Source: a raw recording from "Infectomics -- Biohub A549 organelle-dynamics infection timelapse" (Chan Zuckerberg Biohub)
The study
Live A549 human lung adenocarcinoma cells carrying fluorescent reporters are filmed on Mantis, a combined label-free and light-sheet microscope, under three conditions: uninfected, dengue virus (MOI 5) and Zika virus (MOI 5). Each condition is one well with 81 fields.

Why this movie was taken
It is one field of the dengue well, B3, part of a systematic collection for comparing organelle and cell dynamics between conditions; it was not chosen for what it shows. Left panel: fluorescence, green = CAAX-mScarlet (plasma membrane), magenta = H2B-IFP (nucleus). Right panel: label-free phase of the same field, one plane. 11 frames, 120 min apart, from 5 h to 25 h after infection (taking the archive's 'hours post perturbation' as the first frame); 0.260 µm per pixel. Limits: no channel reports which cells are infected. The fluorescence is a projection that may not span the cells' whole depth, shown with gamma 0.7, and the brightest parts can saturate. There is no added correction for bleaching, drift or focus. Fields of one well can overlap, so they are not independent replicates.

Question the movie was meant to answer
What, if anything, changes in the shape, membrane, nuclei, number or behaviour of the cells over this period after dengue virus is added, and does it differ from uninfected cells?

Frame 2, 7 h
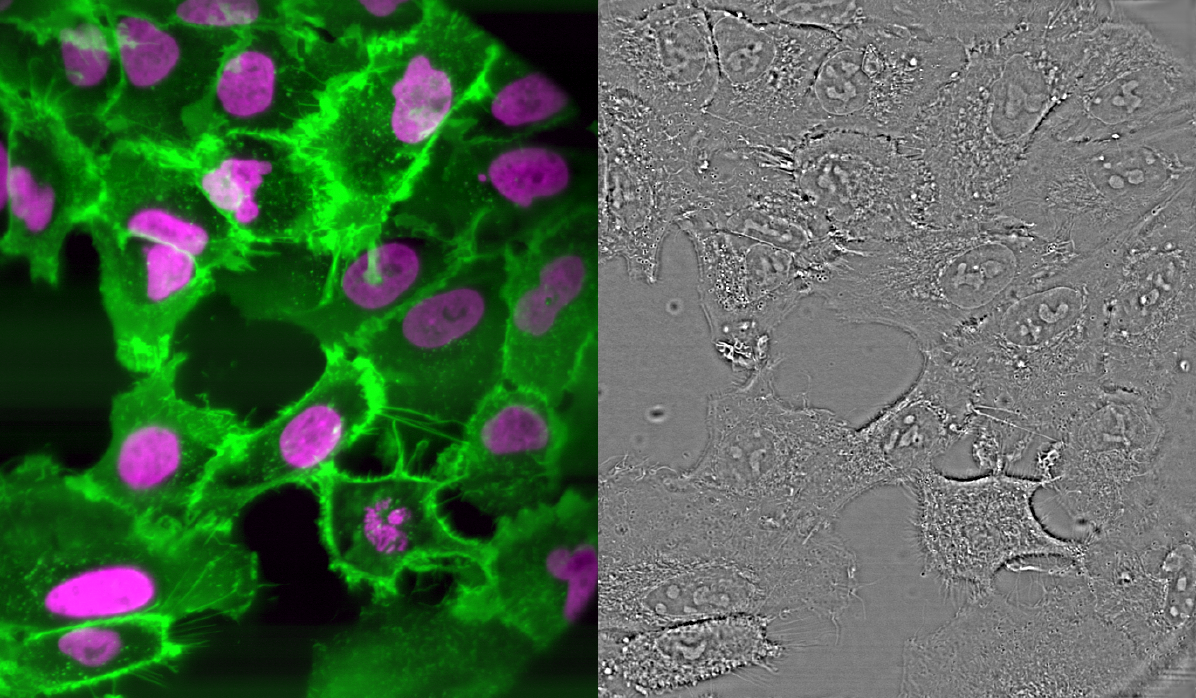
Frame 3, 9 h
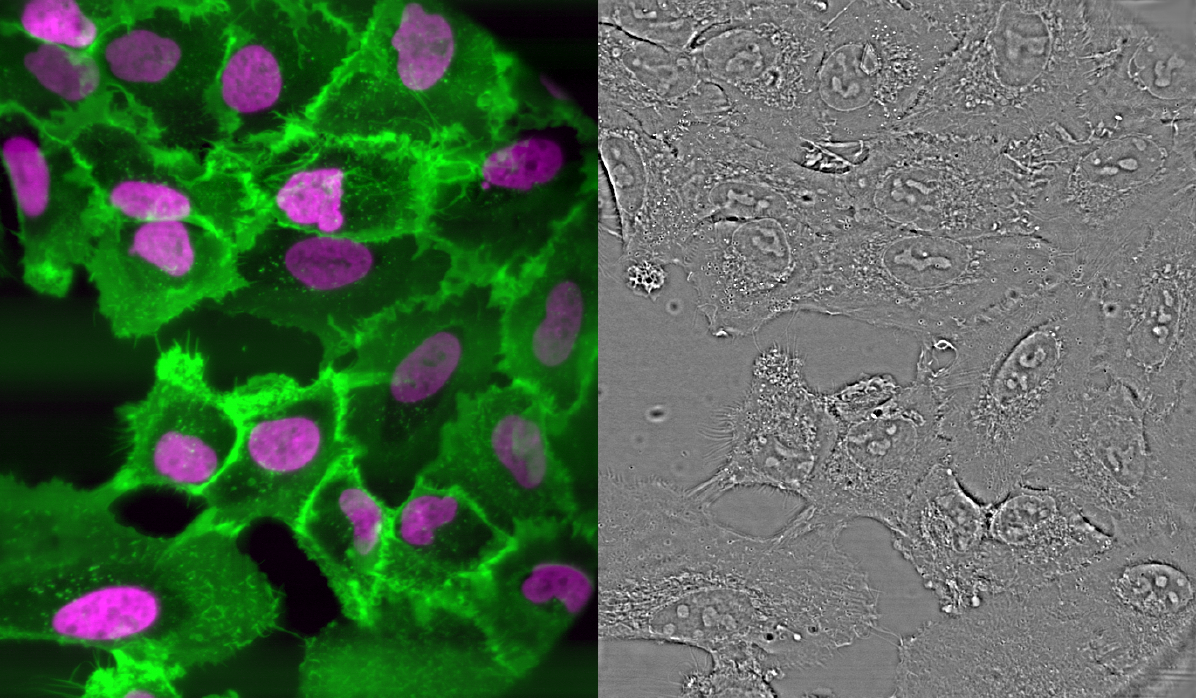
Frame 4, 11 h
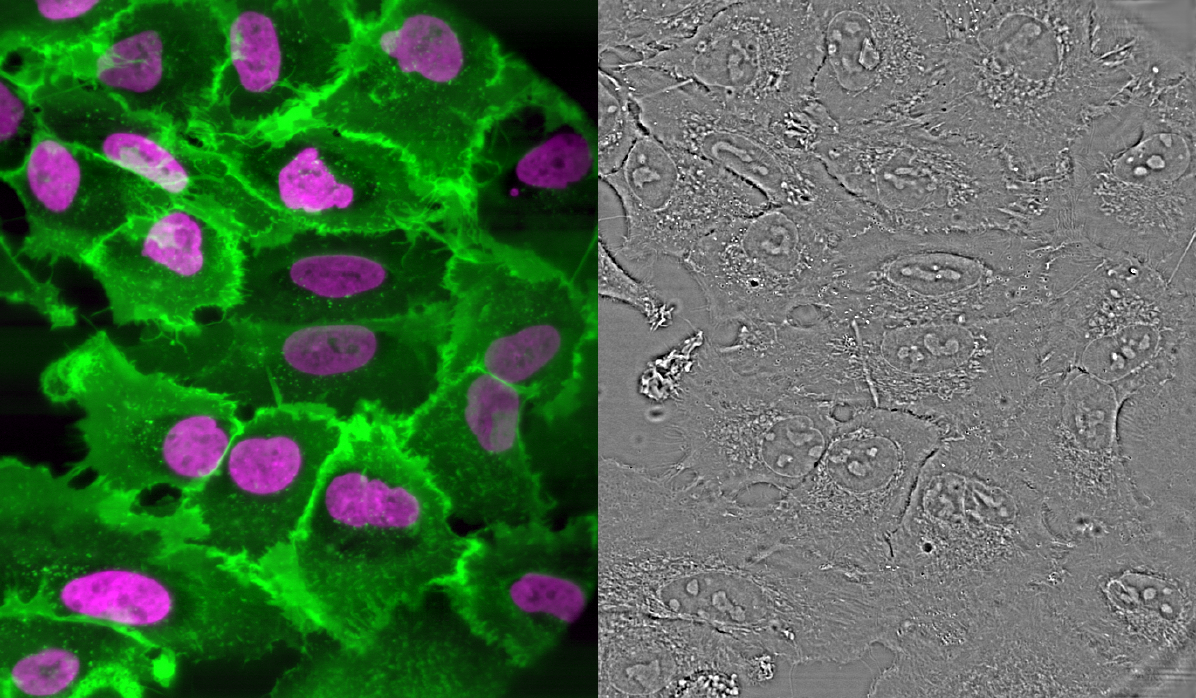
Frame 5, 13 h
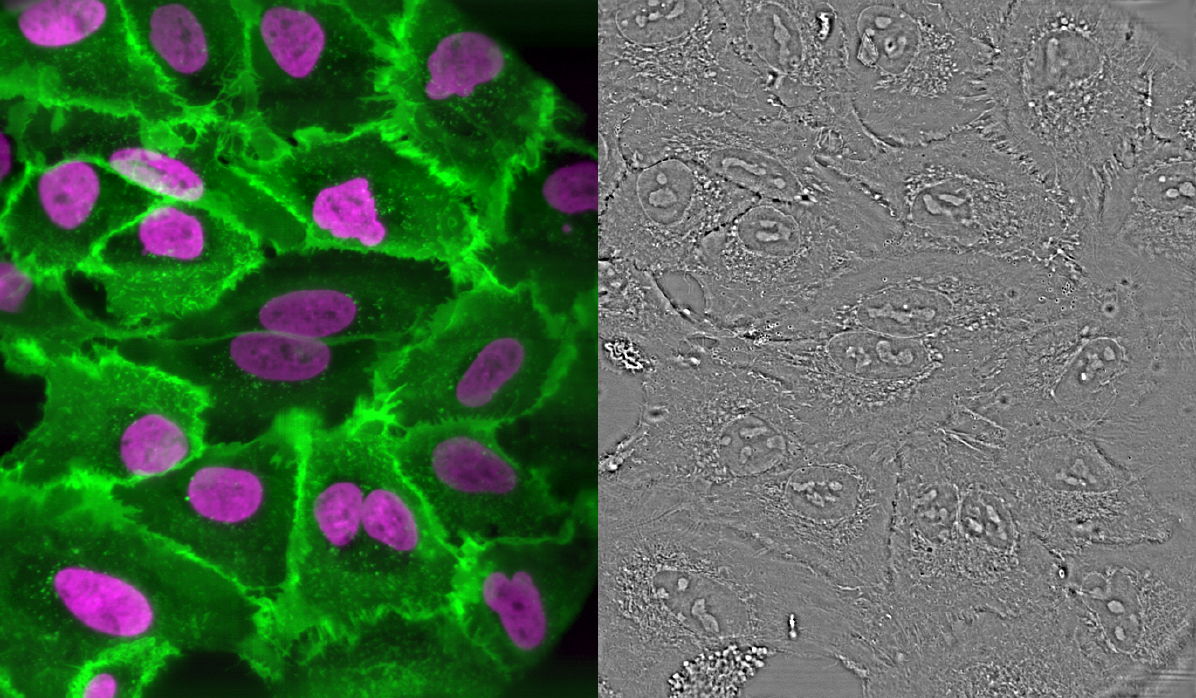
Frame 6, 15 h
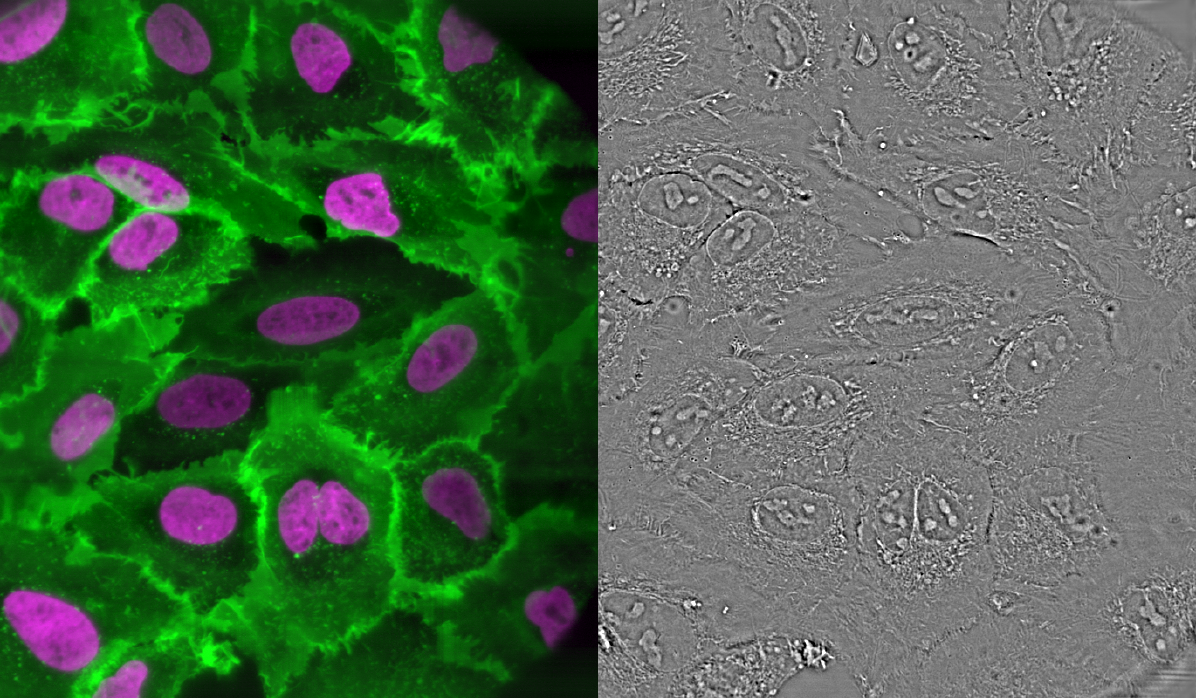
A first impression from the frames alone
A cell that divided without fully rounding lost its furrow, became binucleate and probably died about 8 h later. At 7 h the cell has clumped chromatin but stays polygonal, pinned at its corners. At 9 h a CAAX-rich boundary separates two nuclei. By 11–13 h that boundary is gone and two nuclei share one outline. At 17 h CAAX signal lies over the paired nuclei. At 19 h they are gone and a refractile cluster lies near their old place. Poor rounding is known to disturb spindles and cytokinesis, so rounding failure, furrow regression and death could form one chain. That chain is inference: re-fusion of daughters, or infection as a common cause, is possible. Large multinucleate cells survived in two uninfected fields, so binucleation alone is not lethal.

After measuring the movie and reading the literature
One dividing cell re-merged, then disappeared, probably dead
In a dengue-treated well, one lung cancer cell split in two, apparently merged back into a single two-nucleus cell within about two hours, and 8–10 hours after the split was replaced by debris that looks like a dead cell; nothing shows that infection or a failure to round up was the cause.

First, what was not or could not be tested: there is no infection, midbody or death marker, no 3D stack, no imaging faster than 2 h, and not every division was tracked. One test went against the proposed chain: a poorly rounded uninfected cell divided and kept its boundary.

The event is one cell. It has one nucleus at 5 h and condensed chromatin in a polygonal outline at 7 h. At 9 h two nuclei are divided by a membrane-bright boundary and a phase cleft. From 11 to 17 h they touch inside one outline. Membrane signal between the nuclei, relative to that over them, drops from 9.4 to 1.4–1.8. Seven measurements of four uninfected pairs with visible boundaries give 3.2–8.7; one uninfected multinucleate cell gives 1.5–3.6, so the classes slightly overlap. An overlapping field shows the same cell and agrees, but is not a replicate. Late cytokinesis failure is the best reading. A thin membrane lost in projection is not excluded, and regression and re-merging cannot be told apart.

At 19 h both nuclei are gone and nearby nuclei fit existing neighbours. A 379 µm² refractile cluster lies about 19 µm from the old place. Death or extrusion is likely but inferred. Against it: the cluster holds little H2B, H2B totals were never conserved through this division, and neighbours moved 14–18 µm in that interval, so fast escape is less absurd than the cell's own earlier speed suggests.

The causes are untested. The 7 h frame is a single snapshot, by which time the cell had shrunk from about 1,350 to 620 µm²; its threefold H2B drop could mean part of a taller cell lay outside the slab. The uninfected counterexample, about 770 µm² and polygonal, kept its boundary for the two remaining frames, though its ratio fell from 5.2 to 3.2. Two uninfected multinucleate cells lasted the whole movie, while a large mononucleate cell in the dengue well apparently died by 25 h. So binucleation was neither always fatal nor needed for death. My automatic detector does not give an uninfected death count, because it also flags rounded living cells.

No second case was noticed in 4 non-overlapping movies, scanned by eye. No paper comes with the record. The nearest opened paper is PMC9560164, which describes sibling merging after division in A549. Regression is also shown in other cells (PMC4891019; PMC11090133), and dengue disturbs spindles in HeLa (PMC5303270). What remains new is one example with a probable early death: a known kind of event, of low interest without rates in virus-positive cells.

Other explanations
1) The daughters stayed separate and overlapped: about 12%. For: projection, thin phase line, uninfected separate pair as low as 3.2. Against: 1.4–1.8 here, below all 7 control measurements.
2) True re-fusion of severed sisters rather than furrow regression: cannot be separated at 2 h intervals. Reported in A549 (PMC9560164) and RPE-1/LC-HK2 (PMC4891019).
3) The cell crawled away and the cluster drifted in: about 10%. Leaving needs about 24 µm/h, some 6 times its own earlier speed but only about 2.7 times that of the fastest measured neighbour in the same interval (about 9 µm/h; inference).
4) The cell was pushed above the fluorescence slab alive: about 5–10%. For: the projection may not span the depth. Against: refractile, blebbed appearance.
5) Death unrelated to binucleation (infection, light, crowding): open. A large mononucleate cell in the same well was replaced by refractile blebs between 23 and 25 h.

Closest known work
NEAREST: PMC9560164 (opened in part): single-cell tracking of A549 cells; bipolar division followed by fusion, more often between siblings, more with p53 silenced; cell death also scored. Same: cell line, sisters merging after division. Differs: no virus, and the passages read do not report merging followed by death without another mitosis. Left as new here: only a single dengue-well example, with a probable early death, which is not enough for a claim.
PMC4891019 (opened in part): chrysotile; about 20% of mitotic RPE-1 and LC-HK2 cells regressed after 4–16 h in cytokinesis, some apparently severed daughters fused. Differs: cause, slower regression, cells continued to cycle.
PMC11090133 (opened in part): human hepatocyte organoids; late furrow regression, 5–8% of M phases. Differs: cell type, programmed.
PMC5412395 (review, opened in part): v-Src, furrow regression. Differs: oncogene.
PMC5438690 (opened in part): failed cytokinesis in spheroids. Differs: 3D culture.
PMC4910772 (opened in part): nanotube-induced binucleation. Differs: cause.
PMC5355243 (opened in part): asbestos-induced binucleate cells. Differs: cause.
PMC5303270 (opened in part): DENV-2 in HeLa raises centriolar foci, multipolar spindles, misplaced spindles. Differs: immunofluorescence; no furrow regression or later death in the passages found.
PMC3966871 (opened in part): A549, DENV-2 MOI 5, 28 h: 100% infected, no obvious morphology difference, little death inferred. It argues against routine virus killing by 19 h; strain and conditions may differ.
PMC6721694 (search abstract only): fates of polyploid cells after heat depend on origin.

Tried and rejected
Looked for the pair elsewhere in frame 8 by position and H2B: no match. Compared the lost boundary with an overlapping field and controls: not explained by one acquisition's display, but projection is not excluded. Phase-variance detection of dead cells: the loose threshold flagged edges and granular cells; the strict one flags 2 of 3 uninfected fields, but one hit at 002005 frame 7 is the rounded mitotic cell and hits near (100,95) coincide with a rounded cell that persists. The other uninfected hits were not inspected in phase. My earlier wording, that similar death clusters occur in 2 of 3 uninfected fields, is withdrawn: uninfected death was not established by this detector.
Artefacts: H2B saturation 3.1% at frame 1, 0.7% at frame 2, near zero later. Repeated or spliced frames were not formally tested; cells change between every displayed frame. PROJECTION could hide a thin or oblique membrane, thereby mimicking merging, and could hide nuclei lifted out of the slab, thereby mimicking loss; the single-plane phase image independently shows loss of the two nuclei, but not their destination. EXCERPTING: 2 h sampling hides furrow onset, regression and death. No averaging was applied to the frames; the boundary score is a median across 31 parallel lines.

